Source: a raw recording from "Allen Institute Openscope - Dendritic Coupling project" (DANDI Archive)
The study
Awake, head-fixed mice, free to run on a wheel, watch Gabor-patch sequences or natural movies while a two-photon mesoscope images two depths of visual cortex at once. After habituation, the patterns are violated in later sessions. The project asks whether coupling between apical dendrites and cell bodies depends on how well visual input matches predictions.

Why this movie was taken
It is one of many recordings, not chosen for what it shows. Male mouse 656228 (Cux2-CreERT2;Camk2a-tTA;Ai93, 109 days), posteromedial visual area; GCaMP6f in layer 2/3 pyramidal neurons brightens when calcium rises. Left: nominal depth 46 µm, aimed at apical dendrites (may include upper somata). Right: 148 µm, aimed at cell bodies. A bright cell can ghost at the same spot in the other panel. Contrast is fixed but separate for each panel; motion-corrected and denoised; 3 raw frames averaged, about 0.3 s per frame, 50.12 s in all; scale not recorded. Movies: 'Touch of Evil' forward then reversed 0.8-9.8 s, reversed 10.8-19.8 s; 'worms' reversed then forward 20.8-29.8 s; 'flower' reversed then forward 30.8-39.8 and 40.8-49.8 s; blank screen between. Running averaged 0-13 cm/s per 2.5 s, highest around 12.5-15 and 27.5-32.5 s.

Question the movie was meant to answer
Which dendrites and cell bodies change brightness, when, and does any change go with the movies, their playback direction or running?

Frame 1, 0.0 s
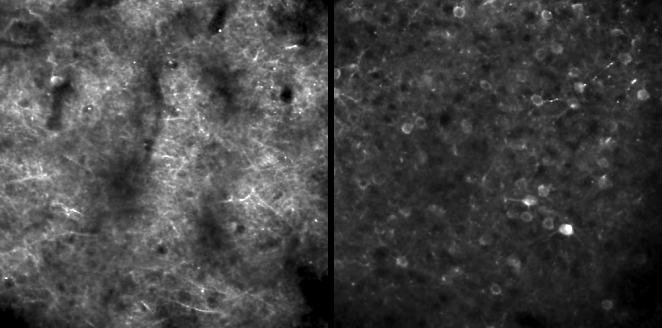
The system is a layer 2/3 circuit in the posteromedial visual area of an awake mouse. Each pyramidal neuron has its cell body in the deeper plane and sends an apical dendrite up to branch near the surface. From other work, layer 1 tufts receive much long-range feedback, while basal dendrites and the soma receive more of the local and feedforward drive. Spikes and strong dendritic events admit calcium, which GCaMP6f reports within a fraction of a second and more slowly loses. The movies, played forward and reversed, will test whether tufts and somata respond together, and whether running changes their gain.

At this moment the screen is blank, and activity looks sparse. Most visible somata are dim rings, because GCaMP6f fills the cytoplasm and is largely excluded from the nucleus. One soma is bright throughout and a neighbour with a visible process is fairly bright; they could be active or simply express more indicator, which a single frame cannot separate. In the superficial plane, a dense mesh of fine neurites surrounds a few brighter dendrite-like segments, while blood vessels, which lack indicator and absorb light, leave dark tracks and shadows. The rounded bright body beside one vessel may be an upper soma. These dendrites cannot yet be assigned to particular cell bodies.

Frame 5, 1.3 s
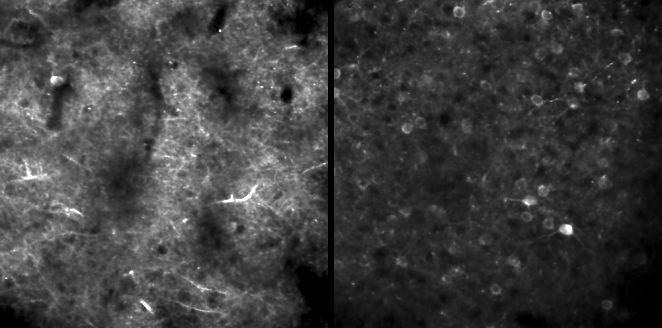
Many superficial dendrite segments take up calcium together just after the forward "Touch of Evil" clip begins at 0.8 s. At least nine pieces spread over most of the plane brighten by 0.9-1.3 s and peak at 1.3-1.6 s. They include a short thick segment, a fork and an oblique branch on the far side of the large vessel shadow, a curved dendrite and a thin process at the field edge. Most point roughly toward one common centre, as branches of a single apical tuft crossing the plane would, although several cells sharing input remain possible. Each lights along its visible length, so calcium probably entered whole branches through back-propagating spikes or a tuft-wide event; in layer 5 neurons, such tuft-wide transients dominate (PMC6974354). The timing fits a visual onset response, but several pieces were already partly raised at 0.0 s, so coincidence is open.

No deeper soma brightens with this event. One had flared at 0.3-0.9 s, mostly before the clip, and is fading. The parent cell may lie outside the plane. The rounded upper body had also brightened by 0.6 s, before the clip, so that rise is probably spontaneous. Another short dendrite, bright at the start, is dimming, consistent with calcium clearance.

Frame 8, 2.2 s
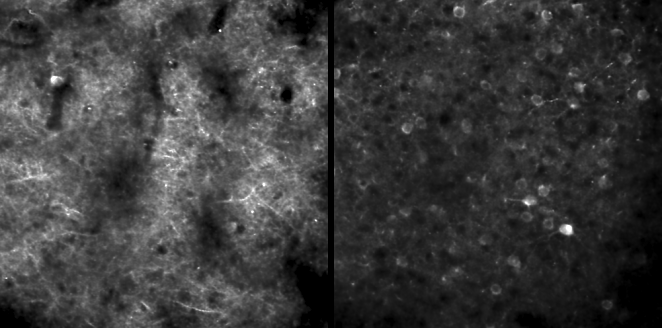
The dendrites that lit up at clip onset are now clearing their calcium, although "Touch of Evil" is still playing. The forked branch, the curved dendrite, the short segment and the process at the field edge are all still bright at 1.6 s, then dim together. By 2.2 s the first two are thin traces of themselves and the edge process has almost merged into the mesh. A fall over roughly half a second suits GCaMP6f following one brief burst, with pumps and buffers removing calcium and no strong new influx. Each branch fades along its visible length, which further supports branch-wide entry. The shared time course could reflect a common drive or branches of the same cell; the frames cannot tell which.

The rounded upper body stays bright, so its signal follows a different course, through continued activity, slower somatic clearance or high indicator content. The deeper somata again show no clear change.

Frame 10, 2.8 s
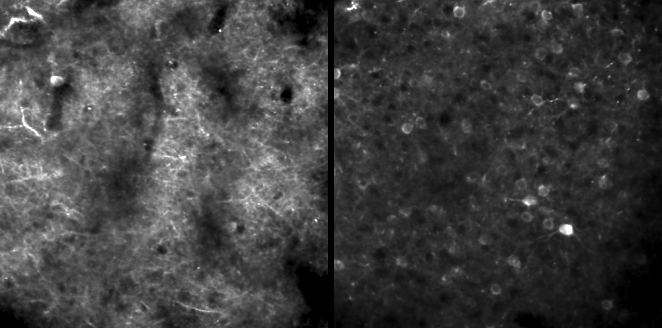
A different set of dendrites now takes up calcium, about two seconds into "Touch of Evil", as the earlier forked branch sinks into the mesh. A thick dendrite in the corner near the rounded upper body and a branched one at the adjacent field edge begin to brighten at 2.5 s, then rise sharply by 2.8 s. The second lights across its branch point, including a beaded side branch, which again favours branch-wide influx through back-propagating spikes or a dendritic event. Their shared timing could mean one parent cell or common drive. This is too late for a simple onset response, so it may reflect later movie content or ongoing activity.

A bright patch also appears in the deeper plane almost directly below the thick dendrite. It may be a ghost, so it is not evidence of soma-dendrite coupling. One deeper cell at the field edge brightens at 2.5 s, just before the dendrites reach full brightness. Two cell bodies also begin to change with them: the upper body starts a second rise, and the brightest deeper soma, although near the display ceiling, brightens around its rim. Most other somata hold steady.

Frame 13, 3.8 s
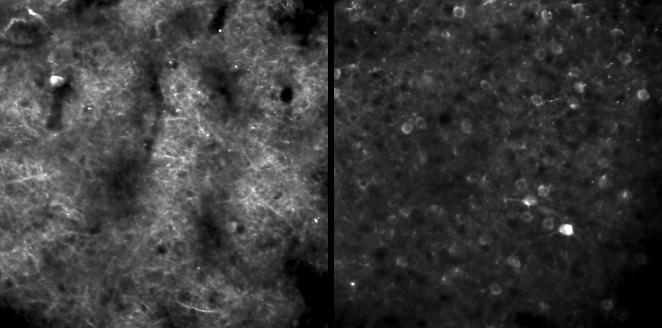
The second set of dendrites is now clearing its calcium, still within forward "Touch of Evil", but at different speeds. The branched dendrite at the field edge stays bright at 3.2 s, fades sharply by 3.5 s and is nearly lost in the mesh by 3.8 s, its side branch fading with it. The thick corner dendrite peaks at 3.2 s, stays bright through 3.5 s and is still visible, though dimmer, at 3.8 s. Larger or continued influx, or slower clearance in a thicker process, could explain the lag, so their shared onset does not establish one parent cell. The deeper patch beneath the thick dendrite dims with it, as a ghost would.

Two cell bodies fire in the same interval. The upper body reaches a second peak at 3.5 s, close to the corner dendrite, and the brightest deeper soma also peaks at 3.5 s, lighting its rim before dimming. In the deeper plane a compact spot lights by 3.5 s and is still bright at 3.8 s, probably a dendrite in cross-section or another small process, and a soma near the opposite edge brightens by 3.8 s. Most other somata stay steady, so this looks like sparse, partly overlapping activity rather than a population-wide response.

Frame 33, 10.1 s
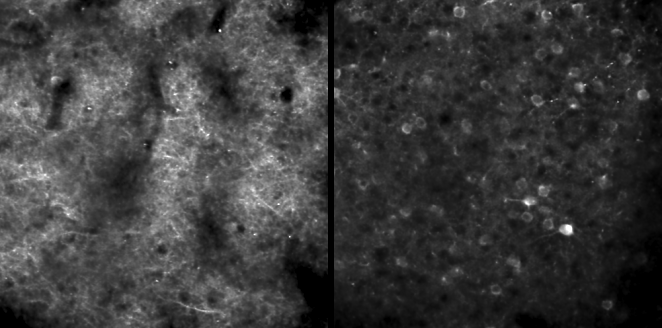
The superficial dendrites return to low activity and stay there for most of the remaining "Touch of Evil" presentation, so ongoing visual input alone does not keep their calcium high. The thick corner dendrite has sunk toward the mesh by 4.7 s, and the compact deeper spot has disappeared. The one clear exception is a weak, brief brightening at 5.0 s of three segments at a field edge, just before the expected direction switch.

The rounded upper body finally clears its calcium, leaving a crescent of cytoplasmic signal from about 6 s onward. That fits an upper soma ending a sustained bout of firing, and shows that high indicator content alone did not explain its brightness. The deeper soma that had brightened near the field edge also fades.

Several deeper cells then fire late in the clip. A small group, perhaps one or two adjacent cells, begins to rise at 7.6 s, jumps at 8.5 s and peaks at 8.8 s; a separate soma elsewhere in the plane jumps in the same frame, and a small spot near the group follows by 9.1 s. All have mostly dimmed by about 10 s. Their rise precedes clip offset and has no clear superficial match, so it could reflect late movie content or spontaneous firing. The brightest deeper soma holds steady here. No population-wide change marks playback reversal or offset.

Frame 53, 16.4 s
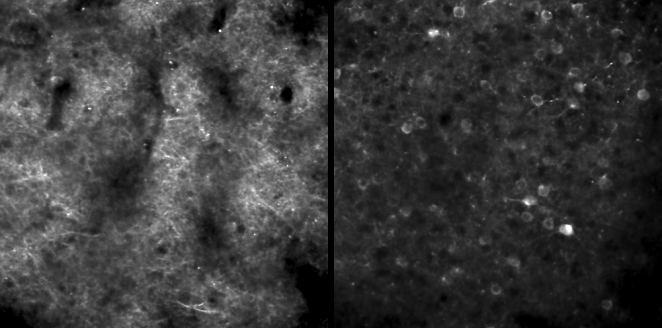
A cluster of dendrites and cells fires about two seconds into reversed "Touch of Evil", after a quiet start to the clip at 10.8 s. None of the dendrites that lit at the first clip onset repeats its response here. Instead the deeper soma at the field edge flares at 12.6 s, 1.8 s after onset and close to its latency in the first clip. The branched field-edge dendrite beside a vessel, the one active at 2.8 s, lights across its fork at 12.6-13.2 s and has cleared by 13.9 s. The corner dendrite that accompanied it before stays dark, so the two probably belong to different cells.

A short superficial segment and a small deeper process brighten together from 12.6 to 13.9 s, as both had been bright at the start. They lie apart in the field, so a ghost cannot explain the match, and one cell crossing both planes could. Around 13.9 s several deeper somata brighten, including the one seen at 3.8 s, which stays loaded from 12.6 to about 15 s. This cluster falls within the fastest running so far, but most cells show no gain change, so locomotion is only a possible contributor.

The deeper group active at 8.8 s relights from 15.8 s with no clear superficial match. A long superficial dendrite at the opposite margin briefly reveals a bright side branch at 16.4 s.

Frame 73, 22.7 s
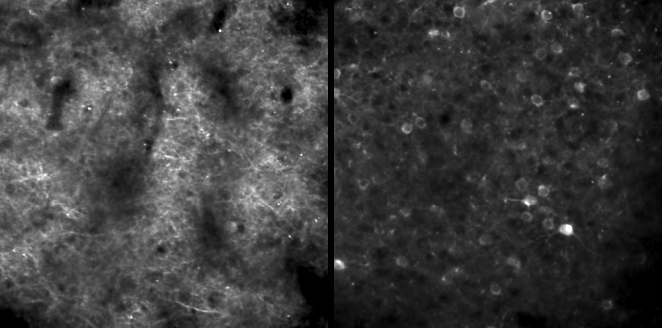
The deeper group fires again across the change from blank screen to reversed "worms", so neither the old movie nor the new clip's onset is needed to drive it. Its second bout peaks at 16.7-17.0 s and decays to a low level by 19.5 s. It is climbing again by 20.5 s, in the blank before the clip starts at 20.8 s, then peaks at 21.7 s and fades by 22.7 s. A rise without a movie makes spontaneous drive the better explanation.

The deeper soma at the field edge rises from 22.4 s and is strongly calcium-loaded at 22.7 s, which suggests a spike burst. It comes too late for a simple onset response. However, this cell also lit about 1.8 s after the start of the two earlier clips, so it has now fired 1.7-1.9 s after three successive onsets, with different scenes on the screen. That could be a delayed visual response or an internal rhythm near the ten-second clip interval.

Meanwhile, the long superficial dendrite has lost its bright side branch by about 17 s, leaving a dimmer main shaft, and beaded deeper processes fade by 20.5 s, consistent with calcium clearance. No population-wide change marks the new movie.

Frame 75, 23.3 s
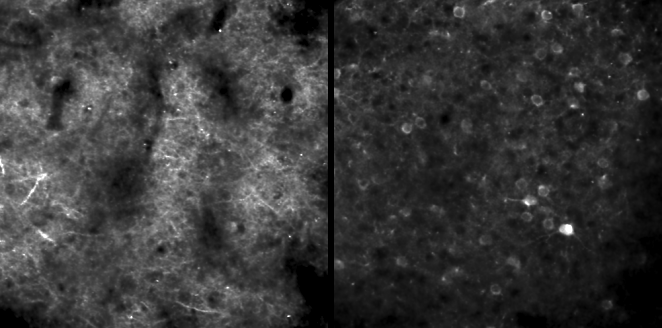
Three superficial dendrite segments near one field edge take up calcium together about two seconds into reversed "worms". They are absent at 22.7 s, bright at 23.0 s, and mostly still bright at 23.3 s, with the short lowest one starting to dim. The oblique branch lights along its whole visible length, again favouring branch-wide entry through back-propagating spikes or a dendritic event. Their shared onset could mean one tuft crossing the plane in pieces or common drive to several cells. It comes too late for a simple clip-onset response.

The deeper edge soma is already falling at 23.0 s and much dimmer by 23.3 s, which fits a brief burst. It lies roughly below these dendrites, but it was already bright while they were dark. Spikes back-propagate within milliseconds, so this order argues against a single shared burst. The brightest deeper soma, by contrast, brightens briefly in the same frames as the segments, from 23.0 s, and is a coincident partner without a visible link. The intermittent deeper group also finishes its third bout; most other somata hold steady.

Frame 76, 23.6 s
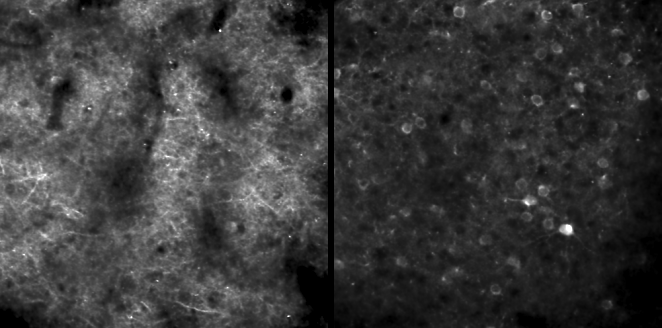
The three superficial dendrite segments are now clearing their calcium together, while reversed "worms" continues to play. All three were bright at 23.0 s and mostly still so at 23.3 s, but by 23.6 s the edge segment and the oblique branch are much dimmer and the short lowest one is a faint trace. Starting and ending within about a third of a second of each other, they probably shared one brief burst, followed by pumping and buffering without much new influx. This strengthens the case for a single tuft or tightly synchronised drive, but cannot decide between them.

The oblique branch fades along its length, while the fork beside it stays somewhat brighter. That fork did not change when the segments lit, so its signal is probably resting indicator where other neurites overlap, rather than calcium from this event.

In the deeper plane the brightest soma also falls back by 23.6 s, after brightening with the segments at 23.0 s. It is a candidate partner, but one coincidence cannot identify the parent cell.

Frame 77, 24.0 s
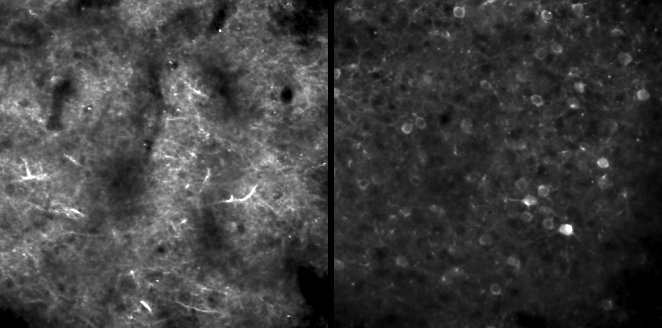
Dendrites across much of the superficial plane take up calcium at once, about three seconds into reversed "worms", and they are largely the same ones that lit together at 1.3 s. Within a third of a second, the thick curved branch beside the vessel shadow, the fork near the field edge, the oblique segment below it, the short thick segment and several scattered pieces all brighten, about as strongly and widely as before. Repeated joint firing of the same pieces, most of them pointing toward one centre, makes a single broad tuft the simplest explanation, although a tightly coupled group of cells would look similar. The repeat also weakens the clip-onset reading of the first event. Running is slow here, as it was then.

The fork flares while the oblique branch that had met it at 23.0 s remains dim. They may therefore belong to different cells crossing there.

One ring-shaped deeper soma brightens in the same interval, and so does an oblique branch beside another vessel shadow. Neither took part at 1.3 s, when the curved branch was just as bright, so this soma is a weak candidate parent for the large group. It may instead go with that oblique branch, although no connecting trunk is visible.

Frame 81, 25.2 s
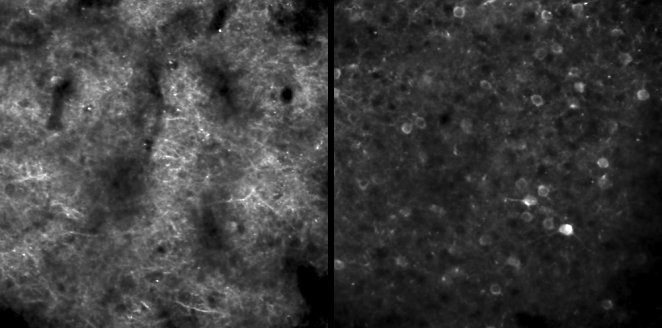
The widespread superficial event is ending, and its dendrites are clearing calcium while reversed "worms" still seems to be playing. Most branches stay bright through 24.3 s, then fade together. Thin oblique and short segments are weak by 24.6-24.9 s, while the thick curved branch is still bright at 24.6 s and is only a faint trace by 25.2 s. This near-common decay suggests one brief, synchronised episode, with thicker branches probably keeping their signal longer because they load more calcium or have less membrane per volume to extrude it.

The candidate deeper soma peaks at 24.3 s but clears more slowly than the dendrites: about a third of its peak remains at 25.2 s. It rose with them, yet the slower fall, and its silence during the first widespread event, leave the pairing with the curved branch weak. Slower clearance in a larger volume, or further spikes in this cell alone, could explain the lag.

The deeper edge soma that flared at 22.7 s fires again at 24.6-24.9 s, as these dendrites fade, then dims. A small process at another margin brightens then too. Both seem to follow their own schedule.

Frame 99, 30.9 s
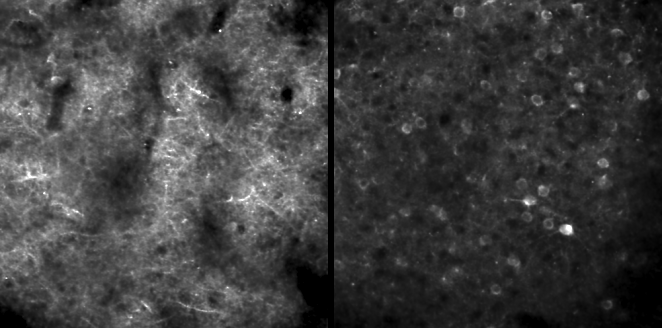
The large superficial group takes up calcium together for a third time, and it does so on a blank screen. The curved branch with its stub, the fork near the opposite edge, its neighbouring oblique branch and the short thick segment all rise by 30.3 s and peak at 30.6 s, before reversed "flower" starts at 30.8 s, and are already dimming at 30.9 s. Spontaneous or internally driven firing can therefore recruit this group, and movie content is not required. Running is near its second peak here but was slow during the other two events, so it is not required either. Two pieces of the earlier pattern light only weakly, so recruitment is not identical each time.

Forward "worms" had evoked no comparable event, although a scatter of small puncta and thin branches brightened from about 27.4 s and stayed raised until 31 s, and the paired superficial segment and deeper process lit again at 27.1-28.1 s.

The ring-shaped deeper soma is only slightly raised when the curved branch peaks, and brightens later, at 30.9 s, which weakens that pairing further. A superficial oblique branch beside a vessel shadow rises in the same period. Most somata stay steady, so a general gain increase is not evident.

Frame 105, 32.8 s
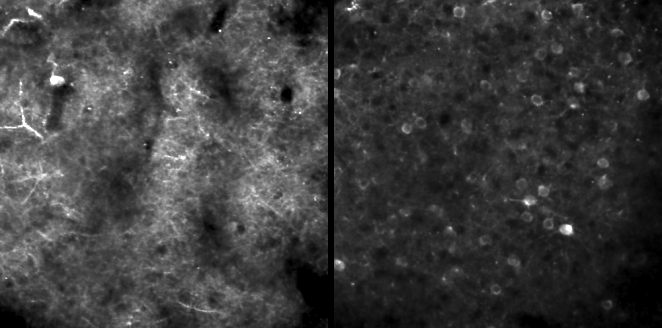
The superficial plane passes from one set of active dendrites to another, about two seconds into reversed "flower". The curved branch has nearly cleared its calcium by 31.2 s, but the oblique branch beside the vessel shadow brightens again to 31.5-32.2 s and fades only by 32.8 s. The ring-shaped deeper soma surges over the same interval, at 31.8-32.2 s. These two also rose together at 24.0 s and were both quiet at 1.3 s, so they are a better soma-dendrite candidate than the soma and curved branch, though no trunk is visible.

The rounded upper body rises slowly from about 30.9 s, then steeply at 32.2-32.5 s, as a soma summing a spike train would. A thin process joined to it brightens too, the clearest visible soma-dendrite coactivation so far. The Y-shaped field-edge dendrite then lights from 32.5 s across all three arms, its third such event after 2.8 and 12.9 s, each about two seconds after a clip begins. The corner dendrite follows at 32.8 s, as it did at 2.8 s. The deeper corner patch may again be a ghost.

The deeper edge soma also fires at 32.5-32.8 s, its fourth event 1.7-2.0 s after a clip onset. Most somata stay steady, so neither clip nor running drives the whole population, but this small set recurs early in clips.

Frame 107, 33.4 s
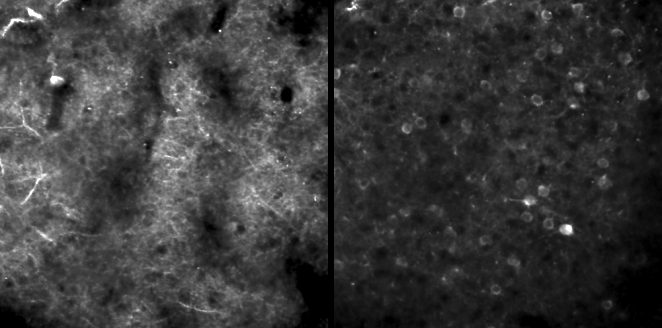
A trio of superficial dendrite segments near the field edge takes up calcium about 2.3 s into reversed "flower". The oblique branch, edge segment and short lowest segment begin to rise at 32.8 s, flare together at 33.1 s and begin dimming by 33.4 s. They are the trio active at 23.0 s, at nearly the same latency into reversed "worms", and they had brightened weakly together at 12.9 s as well. Their joint recruitment early in clips now looks recurrent. One tuft or a shared input would explain this; similar latencies may still be chance.

The deeper edge soma roughly below peaks at 32.8 s, when the trio is only starting to rise, and has mostly cleared by 33.4 s. It again leads, which hints at sequential recruitment, but the overlap is greater than at 23.0 s, so the order is not fixed.

Meanwhile, the Y-shaped dendrite remains bright at 33.1 s, then clears sharply along all three arms. The corner dendrite peaks at 33.1 s and stays bright at 33.4 s, so it again outlasts its neighbour, as at 3.5 s. The upper body remains loaded, and most deeper somata hold steady.

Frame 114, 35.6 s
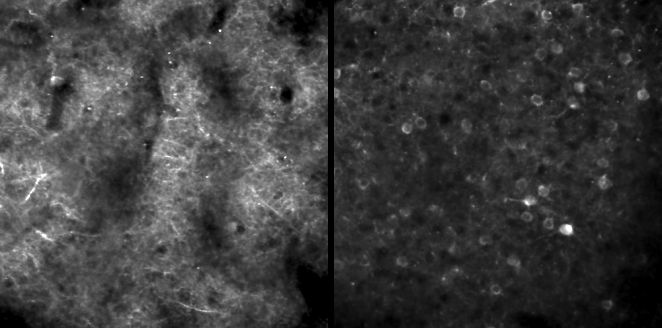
The same trio of superficial segments takes up calcium again at 35.6 s, after clearing fully enough to count as a separate event. The oblique branch, edge segment and short lowest segment fade together by 34.0 s, are low at 35.0 s, begin to rise at 35.3 s and flare by 35.6 s. This third strong joint recruitment strengthens the case for one tuft or a tightly shared input. It falls close to the expected switch from reversed to forward "flower", so a direction-change response is possible. But the earlier strong events came about two seconds into a clip, so no single clip latency governs the trio. The deeper edge soma does not flash beforehand, so the proposed soma-first order also loses support.

The upper body and the corner dendrite both clear between 33.7 and 34.7 s, leaving the body a cytoplasmic crescent. The body then rises modestly again to 35.6 s while the corner dendrite stays low, which argues against treating them as one cell. A small deeper process or cell lights briefly at 33.7-34.0 s, and one soma flares at 34.4-34.7 s, each apparently on its own schedule.

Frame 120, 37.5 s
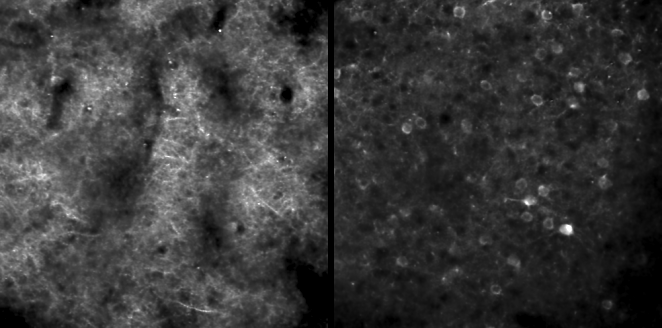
The trio of superficial dendrite segments clears its calcium and the superficial plane falls quiet, although forward "flower" is presumably still playing. The edge segment is fading by 35.9 s while the oblique branch remains bright. By 36.3 s the oblique branch is only a thin trace, and by 36.6 s all three have merged into the mesh. This third decline again takes well under a second, as expected if one brief burst loaded all the segments and pumps and buffers then removed the calcium.

The fork beside the oblique branch keeps a steady, modest signal through 37.5 s, long after the branch has gone. It did not rise with the trio, so this again looks like resting indicator where neurites overlap rather than calcium from this event.

No other dendrite clearly takes over, and the deeper somata hold nearly steady, so the trio still has no identified parent. Ongoing forward playback evidently does not sustain its activity, and one event near the direction switch cannot establish a reversal response.

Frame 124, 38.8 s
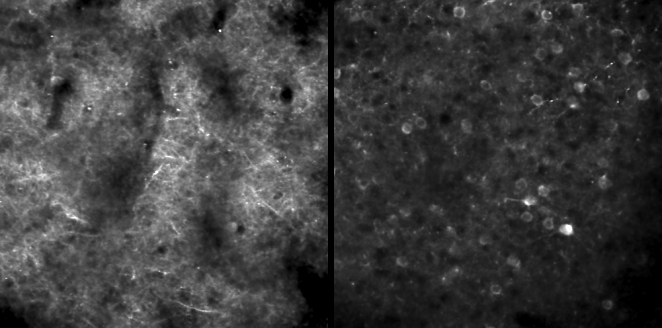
Layer 2/3 neurites at both depths take up calcium late in forward "flower", ending the quiet spell. In the superficial plane, an oblique branch beside the large vessel shadow is unremarkable through 38.1 s, begins to rise at 38.5 s and is bright along its visible length by 38.8 s, favouring branch-wide entry. It lies well away from the oblique branch active around 31 s, so this is a new participant. A thicker, forked-looking dendrite across the shadow and short pieces below brighten with it.

In the deeper plane, strings of bright beads appear at 38.5-38.8 s along several thin processes among the upper-field somata. They resemble the strings visible at the start and again around 9.5, 13-14 and 17 s, and the beads rise and fall together, as if on one or a few neurites. They could be boutons on local pyramidal axons, or swellings on thin basal dendrites; they have no superficial counterpart, so a ghost is unlikely. Nearby somata hold steady, so the parent is unidentified.

Near-coincidence across depths permits common drive or one cell's spikes but establishes neither. The timing, over three seconds after the expected direction switch, argues against a simple reversal response.

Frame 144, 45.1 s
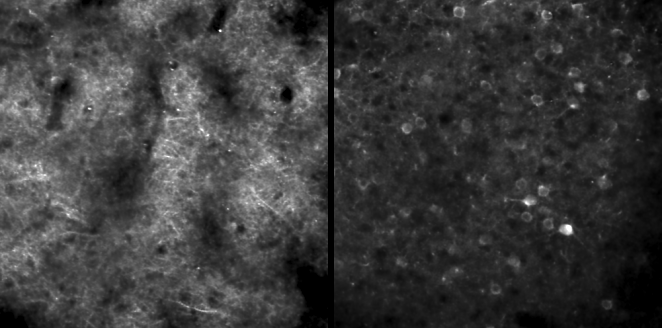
The superficial dendrites clear their calcium quickly and stay quiet, while the beaded processes in the deeper plane remain loaded longer. The oblique branch and the short pieces below it have sunk into the mesh by about 40 s, and the forked dendrite across the vessel shadow is back to a modest signal. The deeper bead strings are still bright at 40.3 s, thin out by 41.0-41.6 s and are gone by 42.2 s. A plateau of about two seconds is longer than one brief burst should leave in GCaMP6f, so their parent axon or dendrite probably kept firing. This weakens the idea that one brief burst drove both depths.

Reversed "flower" repeats from 40.8 s, offering a direct test. The upper body, corner dendrite, Y-shaped dendrite and trio, all active around two seconds into the first showing, show no rise at any time in this stretch. Their earlier recruitment therefore was not reliably tied to the movie. The deeper edge soma does brighten, weakly, at 41.9-42.2 s, about 1.4 s after onset. It has now lit in the first two seconds of all five clips, although this last response is small. Most other deeper somata hold steady.

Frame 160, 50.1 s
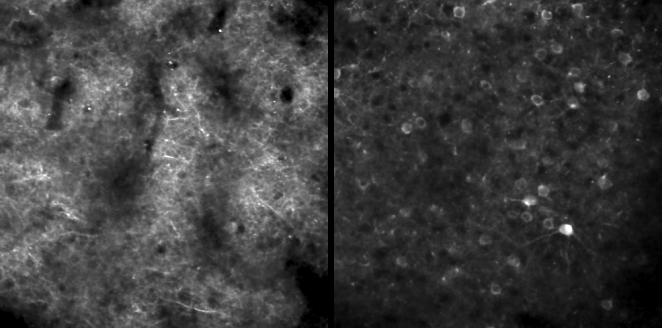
The brightest deeper pyramidal cell loads its dendrites with calcium at the end of the recording. Several thin processes radiating from its soma, probably basal dendrites, start to brighten around 49.5 s and are traceable well away from the cell body by 49.8-50.1 s. Simultaneous brightening of several branches suggests a spike burst back-propagating through the arbor. The soma itself hardly changes, but its centre sits at the display ceiling, which can hide firing. The rise begins at or just before clip offset at 49.8 s, leaving little room for an offset response. No clear superficial partner lights with it.

Before this, forward "flower" brought one brief, partly coordinated episode. A short superficial segment lit at 46.6-47.0 s, a deeper soma flared at 47.0 s, and the forked superficial dendrite and short piece active at 39 s lit again at 47.3 s. The deeper bead strings also brightened from 46.6 s, as they had around 39 s. Co-activation across depths thus happened twice, though the strings had also lit without these dendrites. The trio shows no response at this direction switch, so its event at 35.6 s was not repeated.

Most recruitment looks sparse and intermittent, without a reliable tie to movie or direction; the deeper edge soma's recurrence early in each clip is the main exception.

